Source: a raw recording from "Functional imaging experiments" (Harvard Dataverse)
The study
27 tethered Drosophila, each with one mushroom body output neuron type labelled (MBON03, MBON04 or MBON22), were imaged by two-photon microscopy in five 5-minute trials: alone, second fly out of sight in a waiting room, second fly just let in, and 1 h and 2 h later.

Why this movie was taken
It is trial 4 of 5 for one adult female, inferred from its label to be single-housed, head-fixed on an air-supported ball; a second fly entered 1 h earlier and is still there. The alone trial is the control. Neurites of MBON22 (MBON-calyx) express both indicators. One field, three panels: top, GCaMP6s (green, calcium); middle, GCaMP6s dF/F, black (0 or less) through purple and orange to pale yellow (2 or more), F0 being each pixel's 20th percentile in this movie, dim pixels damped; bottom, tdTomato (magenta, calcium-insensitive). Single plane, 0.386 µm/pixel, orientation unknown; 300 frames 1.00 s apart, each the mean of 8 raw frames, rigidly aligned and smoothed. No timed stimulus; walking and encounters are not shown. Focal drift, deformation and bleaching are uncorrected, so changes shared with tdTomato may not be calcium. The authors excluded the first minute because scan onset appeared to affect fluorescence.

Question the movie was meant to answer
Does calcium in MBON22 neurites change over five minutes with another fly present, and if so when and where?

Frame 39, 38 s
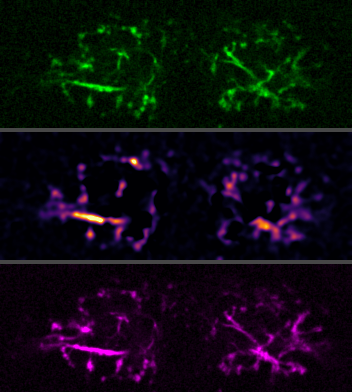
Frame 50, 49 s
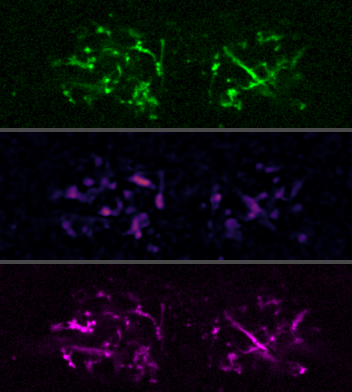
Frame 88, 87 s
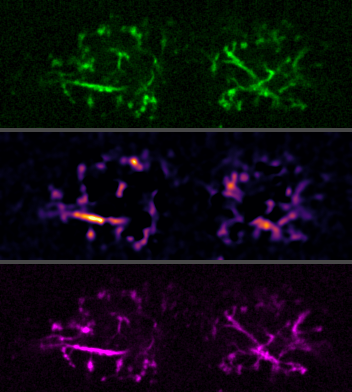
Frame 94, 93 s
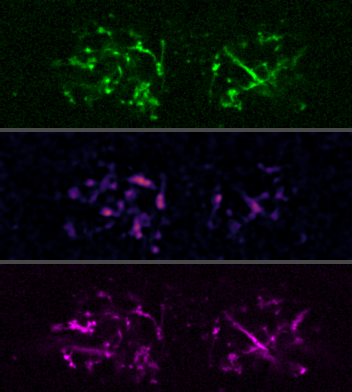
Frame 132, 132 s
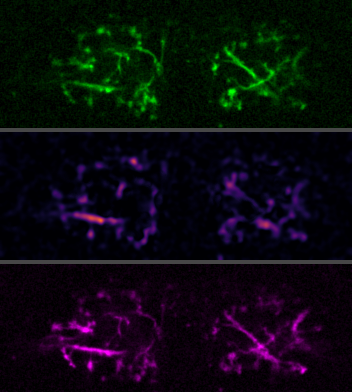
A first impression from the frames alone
Outer branches of both arbors slowly gain and lose GCaMP6s together while the inner arbor stays nearly level. Relative to tdTomato, outer GCaMP6s peaks near 25, 170, 205, 225 and 280 s on both sides and stays low from about 50 to 150 s. The inner branches do not follow. The clearest depth-matched pair is 170 to 171 s against 188 to 193 s: tdTomato shows nearly the same branches, but outer dF/F is much stronger at 170 s. If this is calcium, a bilateral input, perhaps arousal or movement related, reaches one part of MBON22 (or another labelled cell) without engaging the calycal part. A compartment like this is not in the background. Attribution to the second fly is not supported, because similar fluctuations were noted in the trial with that fly out of sight.

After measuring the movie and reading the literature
Two intermingled neuron trees show separate calcium rhythms
In one fly, where one type of memory-centre output neuron was meant to be labelled, the outermost branches on both sides of the brain brighten and dim together over seconds while the inner branches beside them barely change, and neither focus shifts nor dye fading account for it.

Three tests that this claim needs could not be run: a calcium-insensitive green control, a volume stack to identify the branches, and treadmill regression. The result is therefore a signal and its place, not a cell or a cause, in one fly.

MBON22 is a single output neuron per hemisphere with dendrites in the mushroom body calyx. The reader proposed that outer branches of both labelled arbors gain and lose GCaMP6s together while inner branches do not. Most flashing in the dF/F panel is brain movement through focus, so the question is whether green changes when tdTomato does not.

It does. Frames 171 and 191 show the same branches in tdTomato (r=0.98), yet outer green is 40% and 46% brighter at the earlier time, with outer red within 1% and inner green within 5%. After 60 s, 6 of 6 left outer peaks have a right outer partner within 2 s and none a left inner one. Depth matching predicts over 90% of outer red and most inner green, so it works, but none of the outer ratio; after a strict depth model the two outer signals still correlate at 0.94. Ring subtraction and removal of saturated pixels leave this unchanged. Averaging, smoothing and alignment treat both colours alike and would not create it.

Seeding from the opposite hemisphere lights up entire branches, one reaching inward, and leaves neighbours dark. These branches have a resting green-to-red ratio near 0.5 against 1.7, with few pixels between. Two trees are thus intermingled.

The signal repeats in 3 of 4 other trials (strict-model r 0.86-0.95), including with the second fly out of sight. The alone trial does not show it, but its plane lacks the right outer branches. Against a clean split, outer and inner are partly related in the 'during' trial (r 0.44 left), some right outer ratio in 'before' follows depth, and the inner trees share a small bilateral residual.

Identity is open. MBON-calyx is reported to have pedunculus and lateral-horn dendrites (PMC4273437), so a separate domain of the same cell is possible; the bimodal ratio slightly favours a second labelled cell. Arousal or movement is unsupported: a crude brain-motion proxy is not positively related in any of five trials.

The source paper was not found and the record is silent. The nearest work is localised activity in the APL neuron (PMC7541083). A mask averaging both trees would mix two signals.

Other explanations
1. Axial motion or focus: about 5%. For: frequent depth jumps dominate the dF/F panel; 70% of right outer green and 30% of left outer green follow depth here; in 'before' 51% of the right outer ratio does (83% in the earlier, non-detrended version). Against: outer ratio unexplained by depth in this movie, residual left-right r 0.94, while the same matching predicts red and inner green well.
2. Shading, scattering or laser power: about 3%. Against: red and adjacent inner branches unchanged, whole-branch pattern.
3. Background or neuropil bleed: about 3%. Against: survives ring subtraction.
4. Averaging, alignment, smoothing, projection: about 2%. Single plane, so no projection. Averaging 8 raw frames can blend depths within 1 s, but would blend red equally; smoothing mixes neighbours and would weaken, not create, an outer-inner split; rigid alignment uses tdTomato for both channels. F0 and dF/F scaling were not used.
5. pH or other non-calcium GCaMP change: about 2%; untestable.
About cause: arousal or movement is untested directly (no treadmill data). The only proxy, tdTomato motion energy, gives r -0.01, -0.06, -0.36, -0.27, -0.17 over 5 trials, p 0.96, 0.73, 0.049, 0.055, 0.29: none positive, so it gives no support. Response to the visible second fly: not supported, since the signal occurs in 'before'.

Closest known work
Nearest: PMC7541083 (APL, opened): activity can stay local within one mushroom body neuron. Same kind of phenomenon; differs in cell, and was shown with local and sensory stimulation rather than as a spontaneous, bilaterally locked signal.
PMC4273437 (Aso 2014, opened): MBON-calyx/MBON22, one cell per hemisphere, dendrites in calyx, posterior pedunculus and ventral lateral horn, bilateral crepine terminals. Same cell, anatomy only in the passages read.
PMC4273436 (Aso 2014b, opened): driver MB242A for MBON-calyx, behaviour and sleep; no calcium by branch in the passages read.
PMC10225628 (opened): odour responses of larval calyx output neurons; no independent branches in the passages read.
PMC7909955 (opened): lists MBON22; no branch physiology in the passages read.
PMC7582864 (opened): social experience and gamma Kenyon cells; no MBON22 in the passages read.
PMC12214772 (opened): ratiometric motion-corrected imaging in larvae; method only.
Left as new: two trees with different indicator ratio and different spontaneous time courses in an MBON22-labelled adult, the outer one locked across hemispheres.

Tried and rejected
- Depth as sole cause: nearest-neighbour matching, matched pairs and a strict 12-component model; rejected, with red and inner green as positive controls.
- Saturation: clipped pixels removed, result unchanged.
- Background: ring subtraction; unchanged here, weaker for unmatched time courses in dim trials.
- ROI circularity: seed map from the opposite hemisphere.
- Movement: brain-motion proxy, no positive relation. Treadmill regression could not be run.
- Alone trial as control: unusable.
- Complete outer-inner independence: rejected for 'during' (r 0.44 left).
- A perfectly silent inner tree: rejected; it has a small bilateral residual (r 0.78 in this movie, SD 0.03).
- Not possible here: GFP control, volume stack, other flies.

